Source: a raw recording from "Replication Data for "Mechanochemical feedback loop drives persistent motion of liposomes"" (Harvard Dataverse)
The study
A cell-free reconstitution with no living cells. Purified E. coli MinD (an ATPase that binds membranes with ATP) and MinE (which stimulates its ATP hydrolysis and release) are combined with cell-sized liposomes on a negatively charged supported lipid bilayer and imaged by confocal microscopy. Paper defaults: 2.5 µM MinD, 5 µM MinE-His (20% Atto488-labelled), 2.5 mM Mg-ATP.

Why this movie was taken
It is one of many recordings, often crops around single liposomes, that vary buffer salts, lipid phase separation and MinE tag position. Here the liposome is phase-separated (DOPC/DOPG/DSPC/cholesterol), in 0 mM MgCl2, 100 mM KCl. Panels, left to right: MinE (green), lipid dye (red), merge; identities are inferred. Overlap looks yellow in the merge. The dye labels the disordered lipid phase, so ordered domains are dark; it is also in the bilayer. MinD is not shown. The view is from above; plane or projection unknown, so height and side views are unavailable. 77 frames, 100 s apart, 0 to 126.7 min by the printed clock. Scale bar 5 µm (about 0.060 µm/pixel, enlarged 3x). Time of protein addition is unknown. The recording was not selected for its content and may be uneventful.

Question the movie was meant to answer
How, if at all, do MinE on the bilayer and liposome, and the liposome's position, shape and lipid domains, change over time?

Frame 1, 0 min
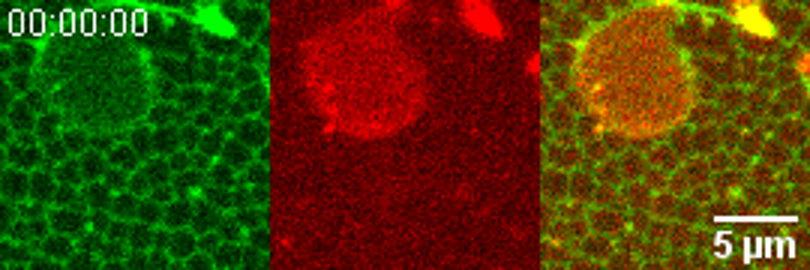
This is a cell-free system in which purified MinD and MinE share two membranes, a supported bilayer and a liposome about 7 µm wide lying on or near it. MinD binds ATP, dimerises and inserts its amphipathic helices into anionic membrane. It then recruits MinE, which triggers ATP hydrolysis and sends MinD back into solution to exchange its nucleotide. In other reconstitutions this cycle produces travelling waves or nearly stationary patterns. Here the experiment asks whether the proteins reorganise over two hours, and whether the liposome moves, deforms or rearranges its lipid domains with them.

The proteins have already patterned the bilayer: MinE forms a connected mesh around MinE-poor patches 1–2 µm across, while the lipid dye there stays nearly uniform, so the mesh reflects protein rather than lipid organisation. One frame cannot show whether it is static or turning over. MinE also lines the liposome's edge, with a weaker, unmeshed signal inside. Disordered lipid fills most of the liposome, and a dye-poor notch on the side facing the bright neighbouring lipid body may be an ordered domain. A thin MinE-rich strand runs from that body to the liposome's edge, possibly a membrane tether.

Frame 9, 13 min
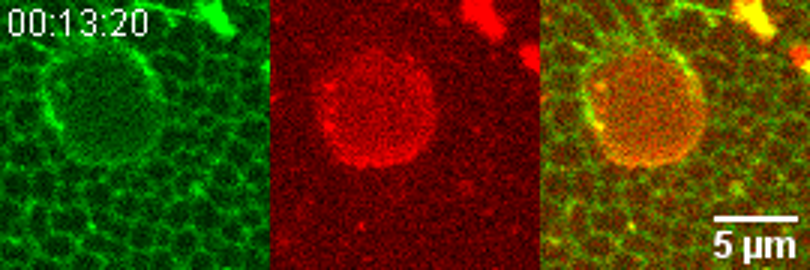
The liposome moves about 2 µm across the bilayer, away from the neighbouring lipid body, while it rounds up. Bright spots in the surrounding mesh stay put, so this is not stage drift. Most of the travel comes in the first 8 minutes, then it slows. The trailing side first narrows to a blunt taper and then draws in, as if membrane were being released from a contact there.

MinE on the liposome is now polarised: it brightens along the flanks and trailing shoulder but stays weak at the leading edge, where the dye forms a brighter crescent. Behind the liposome, MinE lines fan out over bilayer it has just vacated, perhaps mesh reforming or stretched along its path. MinE-linked differences in adhesion could drive the motion, but passive relaxation or flow remain possible.

The notch disappears with rounding, so it may have been shape rather than an ordered domain. The strand stays beside the lipid body as the liposome leaves, weakening the idea of a tether holding it.

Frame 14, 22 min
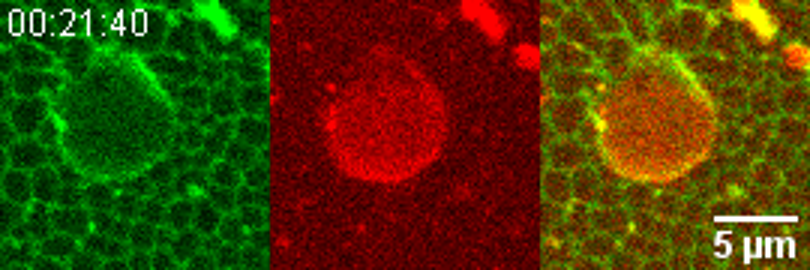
The liposome keeps creeping over the bilayer in roughly its earlier direction, but only about 1 µm in 8 minutes, against fixed mesh spots. Its trailing side tapers again, so the rounding was temporary. The rear membrane probably lags because adhesion still holds it.

Two dye-bright spots on one flank support local pinning: both stay almost fixed while the liposome slides past. The upper ends up just outside the retreating edge, and the lower stays at the edge within a MinE-rich streak. They could be contacts drawing out membrane, or simply lipid specks on the bilayer.

MinE remains polarised, strongest along the trailing flanks and weak at the leading dye crescent. At the rear it outlines a faint, dye-poor cap, either an ordered domain or thin membrane partly out of focus. Behind it, the fanned MinE lines increasingly join into large, closed cells, favouring mesh reassembly on vacated bilayer. Whether MinE drives the motion or merely marks the contact remains open.

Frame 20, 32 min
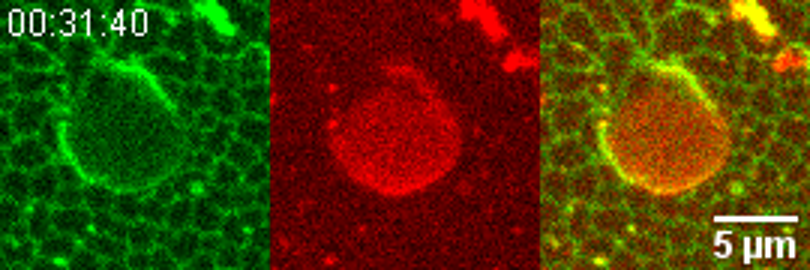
The liposome keeps creeping away from the lipid body by just under 1 µm in 10 minutes, now veering sideways. MinE polarity shifts with it: the patchy MinE on the flank carrying the two dye spots becomes a continuous band reaching round toward the front, while the opposite, advancing flank is now weakest. Motion toward the MinE-poor side fits a protein-linked adhesion difference, but MinE could equally be accumulating where membrane lags.

At the rear, a thin arc of dye-positive, MinE-rich membrane sharpens within the first couple of minutes, then slowly draws in and curls around a dye-poor gap. An ordered domain could fill that gap, with the arc as its disordered border. Alternatively, the arc is a trailing lip or fold of membrane still held to the bilayer.

The dye edge draws further from the upper spot, but the lower spot still sits at the edge, where the MinE band begins. Just below it that flank moves only about 0.2 µm while the opposite flank advances about 0.9 µm, so the body widens and local pinning near the lower spot remains possible. No stalk is visible, so the spots could still be specks on the bilayer. MinE lines still converge on the trailing tip, and the distant mesh is largely static.

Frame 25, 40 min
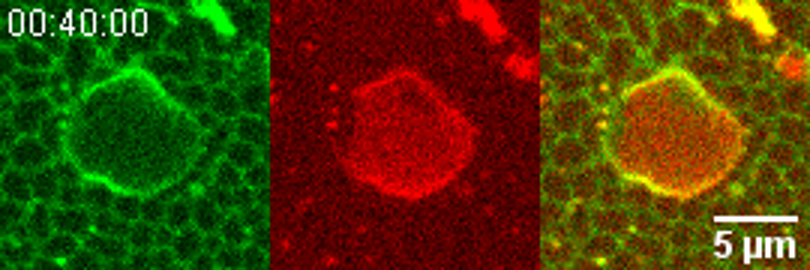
The liposome's rear reorganises abruptly, between 35 and 37 min, after several minutes of slow change. The dye-positive arc becomes a complete angular rim, disordered lipid now occupies most of the formerly dye-poor cap, and a smaller dye-poor notch remains on the flank facing the two fixed spots. An ordered domain could have slid or rotated to that flank; equally, a trailing lip could have snapped into a new adhered shape or changed its position relative to the focal plane. The straight edges and corners that persist to 40 min suggest membrane held taut between local attachments.

The advancing, MinE-poor flank pushes out by about 1 µm, whereas the MinE line near the lower spot moves only about 0.2 µm. The body therefore widens more than it travels there, and the distant mesh remains static. MinE weakens on the spotted flank and concentrates at the rear corner and the kinked front-flank edge. Its faint line lies outside the receding dye and in almost its old place, so it more likely marks dye-poor liposome membrane than newly vacated bilayer. Uneven adhesion still fits, with one side held and the other spreading, but this does not show that MinE drives the motion.

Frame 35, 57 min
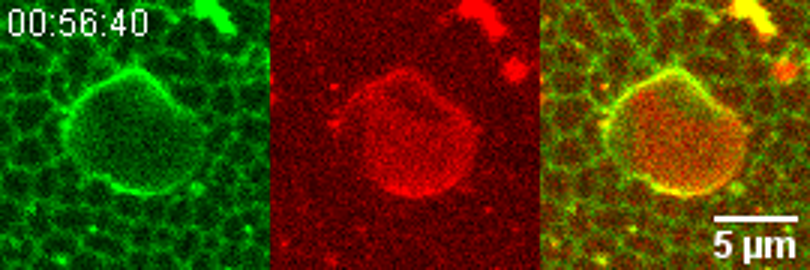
The liposome has essentially stopped, and its lipid phases now rearrange within an almost fixed outline. Disordered lipid thins slowly inside the flank facing the two dye spots, then the edge switches abruptly between 48 and 50 min. A thin arm of disordered membrane lengthens by about 2 µm along the rear flank to the lower dye spot, while the rim on the lower flank loses its dye in the same step. The dye-poor gap thus moves from beside the spots toward the lower flank, leaving a broader crescent there, and a second dye-poor patch grows just inside the rear corner.

MinE still outlines the crescent, and no mesh appears inside it. The crescent is therefore probably ordered liposome membrane rather than vacated bilayer, so some of the earlier dye "retreat" was likely a moving domain boundary.

MinE strengthens along the new arm within the next frame or two and fades from the lower flank over several minutes, so here lipid changes first and MinE follows. That fits Min proteins preferring the disordered phase, where anionic DOPG probably concentrates. Yet the MinE signal inside the crescent rises slightly as dye leaves, perhaps from bilayer below. The distant mesh stays largely static, and MinE polarity without travel weakens a simple polarity-drives-motion account.

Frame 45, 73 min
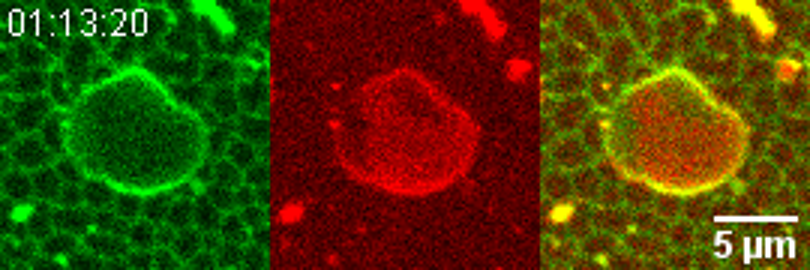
The ordered crescent proves to be a mobile part of the liposome membrane. Disordered lipid and the ordered domain exchange places around the edge while the outline and rear corner barely move. Little changes until 65 min. Between 65 and 67 min disordered lipid returns abruptly along the lower flank, and by 73 min its rim nearly reaches the lower dye spot. The disordered arm that had reached that spot meanwhile shortens gradually toward the rear corner. The dye-poor gap contracts into a smaller patch beside the spots. Both boundaries shift in the same rotational sense, now opposite to the switch at 48–50 min, so the domain probably slides back and forth around the membrane rather than turning one way, although tilt or a focus change could contribute.

MinE thins where the arm withdraws and rises modestly on the newly disordered lower flank, which supports a preference for disordered membrane. It rises more on the advancing flank, already dye-rich throughout, so phase alone does not set its level. MinE polarity thus weakens without travel. The distant mesh largely persists, and a MinE-coated lipid body appears nearby by 70 min, probably settling from solution.

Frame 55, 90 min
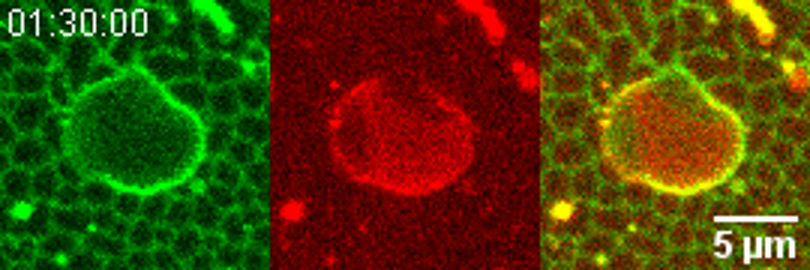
The ordered domain at the liposome's edge continues to change place, now opening at the rear corner while the body stays nearly still. Disordered lipid fades from that corner from about 78 min, and by 83–85 min a dye-poor gap replaces its rim. Disordered lipid meanwhile lines the formerly dye-poor flank, appearing between the two spots at 78 min and reaching past the upper one by about 82 min. The gap can be followed along the edge from beside the upper spot to the corner, in the same rotational sense as the preceding shift, and then largely settles. That continuity favours one sliding domain, but a dye-poor patch remains inside the spotted flank, so separate domains shifting, or tilt, are not excluded.

MinE still traces the corner, now as a thinner line meeting the mesh, so the corner is probably ordered liposome membrane rather than bilayer exposed by withdrawal, although that remains possible. Its loss there supports a preference for disordered lipid, but MinE rises little on the newly disordered flank, so lipid phase alone is not sufficient. The mesh keeps its overall arrangement, with clearer closed cells behind the corner.

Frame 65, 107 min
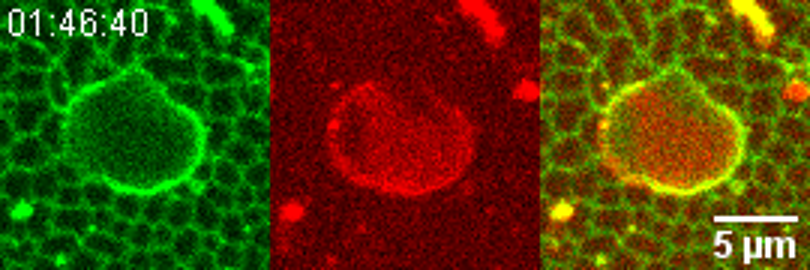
The liposome stays anchored while its ordered region probably widens at the rear corner. The end of the disordered rim on the advancing-flank shoulder draws back by roughly 1 µm, wavering from frame to frame, and the dye-poor notch there cuts deeper inward. This continues the earlier rotational sense, but the rim on the other side of the corner barely advances to close the gap. The domain therefore seems to broaden rather than simply slide; growth by merging, or tilt bringing more of it into view, would both fit.

MinE still traces the corner and thins along the newly dye-poor shoulder, again favouring disordered membrane. Yet it stays weak on the lower spotted flank, which the dye now lines continuously, so phase alone still does not set its level.

The bilayer mesh keeps its arrangement, with elongated closed cells persisting behind the corner. A two-lobed lipid body near the advancing side separates by about 100 min: its dye-rich lobe shifts roughly 0.6 µm away, while its MinE-bright lobe stays put and fades to a spot on the mesh. The different body that settled at 70 min remains strongly MinE-coated.

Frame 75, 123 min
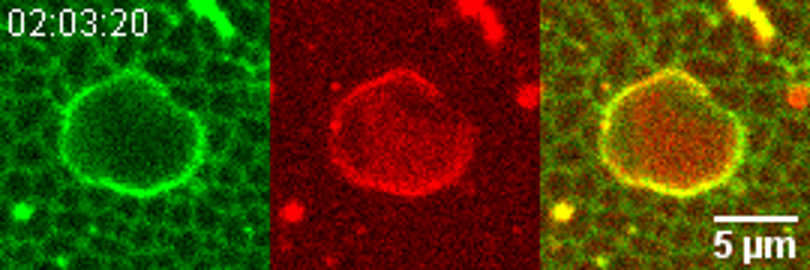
The liposome's lipid phases switch abruptly at the rear corner after about ten quiet minutes. The corner stays dye-poor until 118 min. By 120 min a faint disordered rim crosses it from the spotted flank, and by 123 min this is a sharp arc ending on the advancing-flank shoulder, where the gap now lies. The gap has shifted in the earlier rotational sense within an almost fixed outline, so an ordered domain probably slid round the edge; last interval's broadening was at most temporary. A dye-poor band still lies inside the arc, so tilt or a membrane lip remains possible.

MinE strengthens at the corner as disordered lipid arrives, again fitting its phase preference. It also gradually fills in along the lower spotted flank, long after the dye lined it, leaving MinE nearly even around the edge without travel.

The mesh blurs only at 123 min, after the arc appears. With the liposome edge still sharp, focus drift is likelier than mesh disassembly, but may exaggerate the final changes.

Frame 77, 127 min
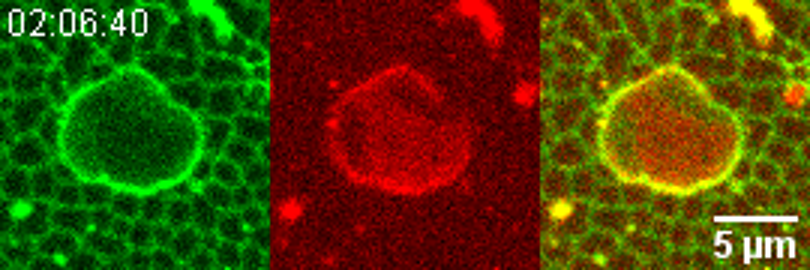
The bilayer mesh comes back into focus within two frames, with bright walls around the same kind of closed, MinE-poor cells and the earlier layout largely kept. That supports focus drift over disassembly for the blur at 123 min. The disordered arc at the rear corner survives the refocusing, though softer, and the gap stays on the advancing-flank shoulder, so defocus alone did not create the domain shift.

The liposome remains anchored; its slight displacement is shared by nearby lipid bodies. MinE keeps encircling it, including the dye-poor shoulder, where the line is thinner but unbroken. The shoulder's inward bend and a small kink on the lower flank sharpen, probably because the plane now sits nearer the adhered footprint, although local deformation is possible. The dye rim on the spotted flank stays about as strong as before, while MinE there rises a little further, so MinE's late gain on that flank is not explained by newly arriving disordered lipid.

The recording therefore ends with a persistent mesh and a stalled liposome whose domains remain mobile; whether Min turnover drove its early travel stays unresolved.

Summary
MinD-ATP normally binds anionic membrane and recruits MinE, which triggers hydrolysis and MinD's release. Here the two proteins have already built a MinE mesh on the bilayer at 0 min, and it keeps its general layout to 127 min. A persistent pattern need not mean static molecules, and MinD and ATP turnover were not measured.

The liposome travels about 2 µm away from a neighbouring lipid body by 13 min, then about 2 µm more, slowing and veering sideways, with MinE concentrated on its trailing side and flanks. It reshapes abruptly at 35–37 min, gaining a cornered outline. The last sideways advance, to about 40 min, is mostly widening, with the flank near the lower spot nearly fixed. It then stalls.

After that its lipid phases keep moving within an almost fixed outline. The dye-poor, probably ordered, gap shifts toward the lower flank at 48–50 min, reverses at 65–67 min, passes the rear corner at 78–85 min and reaches the advancing-flank shoulder at 118–120 min. MinE often strengthens where disordered lipid arrives, at 50 min a frame or two later, but not always. It ends nearly even around the liposome, though display clipping may hide differences. The mesh blur at 123 min was probably focus drift.

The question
The movie answers this partly. It clearly shows a largely persistent MinE mesh (0 to 127 min), liposome movement against fixed mesh spots (0 to about 40 min), a rounded-to-cornered shape change (35 to 37 min), and MinE on the liposome going from polarised to nearly even (32 to 127 min). Dye-poor regions change place at the edge (37, 50, 67, 78–85 and 120 min), most likely ordered domains, although tilt, a membrane lip or focus could contribute.

It does not show the cause. Movement ends while MinE is still polarised, and without a MinD channel, side views or a no-ATP control, Min-driven motion cannot be separated from passive adhesion, relaxation or flow.

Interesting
1. Elongated mesh cells persist behind the liposome long after it stalls. They also trail moving liposomes in two other recordings of this system. The bilayer may keep a memory of its passage, through stretched protein lines or altered lipid. Confidence is fairly high for the pattern and low for the cause. Bleaching MinE there would test turnover, and dragging a liposome without Min proteins before adding them would test for a lipid imprint.

2. Domains often jump within one 100 s interval after quiet periods, first in one rotational sense (37 and 50 min), then back and beyond in the other (67 to 120 min). Boundaries may be pinned by adhesion or protein and then slip. The reversal argues against steady directed rotation. Confidence is moderate to high for the bursts and reversal. Faster z-stacks with an ordered-phase dye, with and without ATP, would separate sliding from tilt.

3. MinE fills in along the lower spotted flank long after disordered lipid lines it, and remains on dye-poor edges. In another recording with MinD labelled, MinD covers the dye-rich membrane but is scarce in the dye-poor cap, where MinE is brightest at the borders. Local MinD, curvature or bilayer contact may therefore also set MinE's level. Confidence is moderate. Labelled MinD on this liposome, a DOPG probe and free-floating liposomes would test this.

